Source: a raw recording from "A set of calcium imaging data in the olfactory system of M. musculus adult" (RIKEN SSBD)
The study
Two-photon GCaMP imaging at several levels of the living adult mouse olfactory system, comparing activity during nasal airflow (natural breathing, artificial sniffing or continuous flow) and during odors at several dilutions.

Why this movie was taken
It is one trial of a concentration series that also includes other acetophenone dilutions, guaiacol and a no-odor blank. The mouse is tracheotomized, with artificial sniffing at one cycle per 0.6 s (inferred). GCaMP3 (brighter when calcium rises) is in mitral/tufted cells of the olfactory bulb; that these are dendrites in glomeruli is inferred. Odor: acetophenone 1:8100 (inferred from the file label). Onset is not recorded; about 55 s is inferred from sampled trials of the series, and the end is unknown. Both panels show the same 497 x 24 µm strip (0.66 µm per displayed pixel). Top: gray fluorescence, lightly smoothed. Bottom: dF/F against the mean of 48-53 s, blurred: black no change, red +30%, yellow +80%, white +150% or more, blue -25%, cyan -50%. 208 frames, 0.106 s apart, each the mean of 3 scans, cover 48.0-69.8 s of a 73 s recording. There is no motion or bleaching correction, so drift can mimic signal; detector offset is not subtracted.

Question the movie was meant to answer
Does calcium fluorescence in this strip change during the trial at this dilution, and if so where, when and in which direction, including with the sniff cycle?

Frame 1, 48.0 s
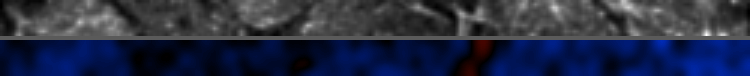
Mitral and tufted cells, the output neurons of the olfactory bulb, fill this strip with GCaMP3-labelled processes. The finely textured, rounded territories are probably their dendritic tufts in several neighbouring glomeruli. The dark gaps between them fit unlabelled periglomerular cells and vessels, and the bright branching process is probably a thicker dendrite. In the mouse, sensory axons expressing one receptor type converge on a glomerulus and release glutamate onto these tufts, while local interneurons inhibit both partners. Calcium can therefore rise with excitation or fall when ongoing activity is suppressed. Receptor neurons also sense airflow pressure, so sniffing alone can drive the bulb rhythmically. Because the mouse breathes through its trachea, artificial sniffs set nasal airflow. The trial asks whether dilute acetophenone recruits or suppresses particular glomeruli beyond that rhythm.

Now, probably about 7 s before odor, no glomerulus stands out as active. Calcium fluorescence sits modestly below its 48-53 s mean in nearly all territories, most toward one end of the strip. A shared low fits the trough of a sniff cycle, but one frame cannot separate that from a focus shift. The only clear increase is a narrow slanted band beside the branching process, where slight tissue displacement is likelier than local calcium entry.

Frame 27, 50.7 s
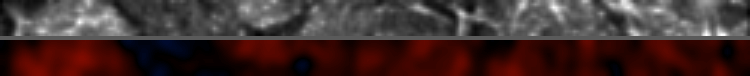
Before the probable odor onset, the mitral and tufted dendrites are cycling with the artificial airflow. Calcium fluorescence rises and falls about every 0.6 s, peaking near 48.3, 48.9, 49.5 and 50.1 s and again now, by roughly 10% either side of the mean in the first bright glomerulus and 6-8% in most others. That is the inferred sniff period, so the opening low was a sniff trough rather than a lasting focus shift.

The territories do not peak together. The far end leads, the middle territories follow within about 0.03 s, and the first bright glomerulus trails the far end by about 0.07 s. The dim territory beside it has a weaker, less regular rhythm and is later still: at 49.7 and 50.2 s it is near its peak while its neighbours are already falling, and it is flat now. Glomeruli in other bulb recordings also have their own preferred sniff phase (PMC7378796), which probably reflects differing receptor input and local inhibition. Stable texture argues against sideways drift, though small focus movements could contribute.

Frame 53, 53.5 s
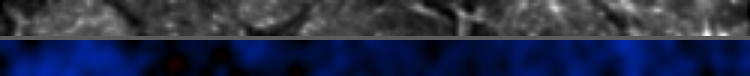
The mitral and tufted dendrites are still following airflow, with no lasting change before the probable odor onset. Calcium fluorescence peaks near 51.3, 51.9, 52.5 and 53.1 s and is low again now, one full cycle per 0.6 s sniff with nearly constant size, so the present dip is a sniff trough rather than suppression.

Glomerular timing also recurs from sniff to sniff. At 51.2 s the far half is already slightly up while the first bright glomerulus is slightly low; at 52.1 s the far half is down and that glomerulus is still near baseline. The far end thus keeps its small lead and the first bright glomerulus its lag, probably through differing receptor input and inhibition. The dim territory is flat or slightly low at 53.1 s while its neighbours are high, and it barely joins the troughs at 51.7 and 53.5 s, so airflow drives it more weakly. Uniform focus shifts would not give opposite signs, though uneven tissue motion might.

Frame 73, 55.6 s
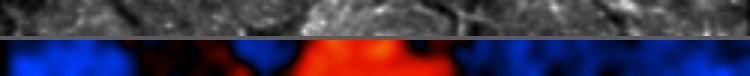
Acetophenone has probably arrived and recruited one patch of the strip: the mitral/tufted dendrites between the small rounded glomerulus and the bright branching process. Until about 55.2 s they only followed the sniff, up with their neighbours at 54.3 and 54.9 s and down with them at 54.6 and 55.2 s. Within the next sniff their calcium jumped from about -6% to +43% in 0.3 s, and it is easing back, near +35%, now. The steep borders match anatomical gaps and the texture holds its position, so receptor-driven glutamate release onto one glomerulus, or two adjoining ones, is a better explanation than a focus shift.

In that same sniff the other territories fail to make their usual rise. The first bright glomerulus has sunk to about -20%, deeper than its earlier lows, while the rounded glomerulus and the far half stay near -10%. Interneuron-mediated inhibition is a plausible cause, but one missed rise cannot establish lasting suppression. The dim territory is near baseline.

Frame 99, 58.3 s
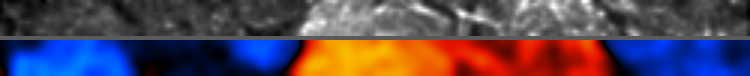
Acetophenone has probably now recruited a second glomerulus, in the part of the far half next to the branching process. Its mitral/tufted dendrites were near -10% until 55.8 s, reached zero at 56.0 s and about +25% by 57.0 s, and they stay raised with a sharp edge at the next dark gap. They start about one sniff after the first patch. Lower receptor sensitivity to a building odor, or early inhibition later overcome, could explain that lag. The branching process rises more gradually, to almost +30%, with little rhythm.

The first patch now beats with the sniff: it peaks near +60% about every 0.6 s from 56.0 s and falls to about +30% between peaks, so each sniff probably brings a fresh volley of receptor input.

The first bright glomerulus settles at about -25 to -30%, the rounded one near -20% and the far end near -10 to -20%. With texture stable, this supports sustained suppression, probably through periglomerular and short-axon cells, though reduced receptor input is possible. It is not all due to acetophenone: in the series' no-odor blank the first bright and rounded glomeruli also sink in this period, by about half as much, while the far end rises slightly.

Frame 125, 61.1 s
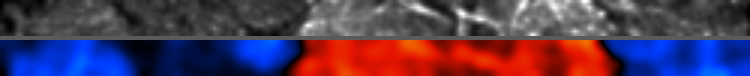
Acetophenone is still driving the same two glomeruli, and their mitral/tufted dendrites are locked to the sniff in nearly opposite phase. The first patch swings between about +60-65% and +30% on every 0.6 s cycle, peaking near 59.0, 59.6, 60.2 and 60.8 s and low again now. The glomerulus beyond the branching process does the reverse, reaching about +30% near 58.8, 59.3 and 59.9 s and dipping to about +20% in between. Before the odor these two territories rose and fell together, so the offset belongs to the odor response; most of it comes from the second glomerulus, whose peak has moved by over a third of a cycle. Shared focus motion would not readily give opposite changes.

Differing receptor latency, with local inhibition, probably sets the offset, so part of the second glomerulus's apparent recruitment lag may be sniff phase. Matching peaks in the first patch give no sign of adaptation.

The first bright glomerulus, the rounded one and the far end stay suppressed throughout. The first two keep only about a fifth to a quarter of their pre-odor rhythm, the far end a little under half; the dim territory remains slightly low.

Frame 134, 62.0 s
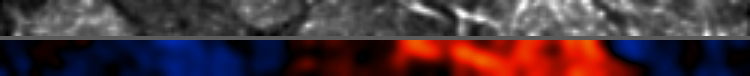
Acetophenone drive is probably ending: the first patch's mitral/tufted dendrites miss their next sniff-timed peak. Their calcium rises from about +30% to nearly +60% by 61.4 s, falls to roughly +22% at 61.7 s, then drops near baseline by 61.9-62.0 s, below earlier odor-period troughs. A repeat of the 61.4 s peak was due about now. The halving time of this fall, about 0.2 s, sets a limit on how long the calcium signal itself lingers.

The second glomerulus dips to about +20% at 61.4-61.5 s, in its usual opposite phase, then climbs to about +30% and stays there. Its dips may therefore depend partly on inhibition recruited with the first patch's volley. The branching process also stays raised, near +30%.

Suppression lifts within about 0.2 s of 61.8 s, in time with a sniff, in the first bright glomerulus (from -24 to -2%), the far end (-21 to -3%) and the rounded one (-20 to -5%), after a small first rise at 61.5-61.6 s. The dim territory sinks slightly. Withdrawn interneuron inhibition is plausible, though an altered sniff could also explain this. Stable texture and opposite changes make a shared focus shift unlikely.

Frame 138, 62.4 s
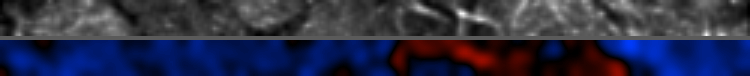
Acetophenone drive now seems to be leaving the second glomerulus too. Its mitral/tufted dendrites fall from about +28% at 62.0 s and +22% at 62.1 s to within a few percent of baseline by 62.3-62.4 s, lower than their odor-period dips and roughly 0.5 s after the first patch collapsed. That lag fits their offset sniff phases, and because calcium fluorescence takes a few tenths of a second to decay, receptor input probably weakened slightly earlier. The branching process falls more slowly and is still near +10%, and the first patch slips just below baseline.

The airflow rhythm is back in the territories that were suppressed. The first bright glomerulus and the rounded one rise slightly above baseline at 62.1-62.2 s, then fall to about -10%, a swing about as large as before the odor and on the same sniff timing. The far end turns down earlier, to about -15%, recalling its pre-odor lead; its level stays lower, which residual inhibition or a small focus shift could explain. The dim territory stays low.

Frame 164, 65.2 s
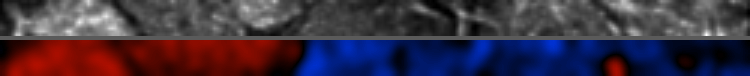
Acetophenone's pattern has inverted: probably after odor ends, the suppressed glomeruli rebound while the driven ones undershoot. The first bright and rounded glomeruli's mitral/tufted dendrites now swing with every 0.6 s sniff between about zero and +15-20%, peaking near 62.7, 63.3, 63.9, 64.5 and 65.1 s, so their mean is raised while the rhythm has its pre-odor size. The dim territory joins later, climbing from -7% at 63.1 s to +13% at 64.0 s, and is about +13% now.

The first patch sinks to about -10 to -17% with only a faint rhythm, as does most of the second glomerulus, near -17% in its deepest troughs at 64.2-64.8 s. Receptor adaptation or lingering inhibition could weaken their airflow drive, while lifted inhibition could release the others. The far end only cycles back to baseline. The sign change follows a glomerular border, and the no-odor blank shows no such inversion while the other acetophenone trials repeat it, so drift is an unlikely cause; mouse glomeruli elsewhere also leave inverted afterimages of an odor (PMC13066794). A narrow process at the tip of the branch decays slowly, to about 64.5 s, and a small structure in the far gap stays near +15%; it too appears only in odor trials, so a slowly responding dendrite or juxtaglomerular cell fits better than focus drift.

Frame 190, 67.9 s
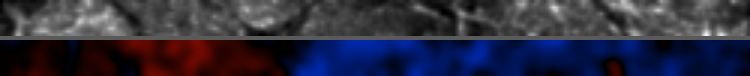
The bulb has not returned to its pre-odor balance: airflow still modulates the mitral/tufted dendrites, on top of the probable post-odor inversion. The first bright and rounded glomeruli rise to about +15-20% on each sniff, near 65.7, 66.4, 67.0 and 67.5 s, and fall back to about baseline between; the broad low at 66.6 s is one of these troughs, on the same 0.6 s phase. The dim territory peaks with them or just after, reaching +17% at 67.5 s, but mostly stays above baseline between sniffs and is near +9% now while the first bright glomerulus is near zero.

The first patch stays about -9 to -17% with a weak rhythm. That outlasts the decay of the calcium signal, so adapted receptor input or lingering inhibition remains plausible. The second glomerulus now climbs to about -5% on each sniff before falling to -15%, and its swing is growing slowly, suggesting partial return of airflow drive. The small structure in the far gap fades toward baseline. Slow focus drift could still add a little to these offsets.

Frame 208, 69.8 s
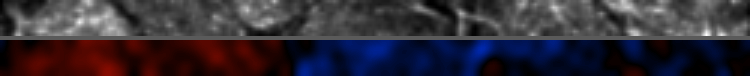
The output neurons remain rebalanced to the end of this excerpt, with airflow rhythm riding on the probable post-odor inversion. The first bright glomerulus's mitral/tufted dendrites peak at about +15-18% near 68.2, 68.7 and 69.3 s, drop to about -5% between, and are rising again now. The far end peaks a little earlier, near 68.1, 68.7 and 69.2 s, at just below baseline, and falls to about -13% after each sniff. The order is the pre-odor one, with the far end leading by roughly 0.08 s and the dim territory following last, and the 0.6 s period is unchanged.

The first patch stays about -8 to -16%, while the second glomerulus varies between near baseline and -16%. Both ripple more strongly than soon after the odor, so their airflow drive is recovering, though not yet fully. Intact timing with altered levels suggests that airflow input persists while its gain or inhibition has changed, although slow focus drift could contribute to the offsets.

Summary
Mitral and tufted dendrites gather receptor input in glomeruli, where local interneurons adjust their gain, so calcium here reflects both drive and inhibition. From 48 to about 55 s, territories rose and fell by up to 10% on every 0.6 s sniff, the far end leading and the dim territory lagging. At 55.3 s, probably as acetophenone arrived, the first patch jumped to +43% within one sniff, then beat between about +60% and +30%. The territory beyond the branching process followed one sniff later, near +25% by 57.0 s, and soon pulsed in nearly opposite phase. Meanwhile the first bright glomerulus settled at about -25%, the rounded one at -20% and the far end at -15%. The first patch collapsed by 62.0 s and the second by 62.3-62.4 s, probably as odor drive ended. By 63.4 s the balance had inverted: the first bright and rounded glomeruli swung between zero and +15-20%, while both driven territories undershot by 10-15%. This inversion, with airflow rhythm on top, lasted to 69.8 s.

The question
Yes. Fluorescence rises in two adjoining territories from about 55.3 and 55.9 s to 62 s (55.6, 61.1 s) and falls in the first bright and rounded glomeruli and the far end. The sign then reverses in most of them, the far end mainly cycling at or below baseline (65.2, 69.8 s). Sniff coupling is clear: a steady 0.6 s rhythm runs through the excerpt, with a stable order of glomeruli outside the odor period. The no-odor blank keeps that rhythm but lacks the two rises and the inversion, so these belong to the odor. Part of the suppression does not: in the blank the first bright glomerulus falls by about 14% and the rounded one by 12%, perhaps from the flow switch or residual odor, while the far end rises slightly. Acetophenone at 1:900 and 1:2700 gives nearly the same map and sizes, so this dilution is well above threshold. Odor timing is still inferred, and there is one trial of each.

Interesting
1. The two driven territories rise together with airflow before the odor but peak in nearly opposite phase during it, as they also do at 1:2700. Differing receptor latency, or inhibition by the first patch's volley, could separate them within each sniff. I am confident in the offset, less in its cause. Changing sniff rate or using continuous flow, while also imaging receptor axons, would test this.

2. Driven territories undershoot and suppressed ones rebound for at least 7 s, far longer than the 0.2 s halving time of the calcium signal, and the other acetophenone trials repeat it. Inverted afterimages lasting seconds are known in mouse mitral/tufted glomeruli, acetophenone among the odors tested (PMC13066794). Receptor adaptation or lingering inhibition could explain the undershoot, and released inhibition the rebound. Imaging receptor axons would separate these; GABA-B block would test presynaptic gain control, although suppression during odor largely survives it in other recordings (PMC8578712).

3. Suppressed glomeruli lose most of their airflow rhythm during odor, then regain it. In the blank the first bright glomerulus also sinks but keeps about two-thirds of its rhythm; with acetophenone it keeps about a quarter. Interneurons may be gating airflow input, so that odor stands out against it; this is tentative, since low fluorescence also hides rhythm. Silencing short-axon cells would test it.

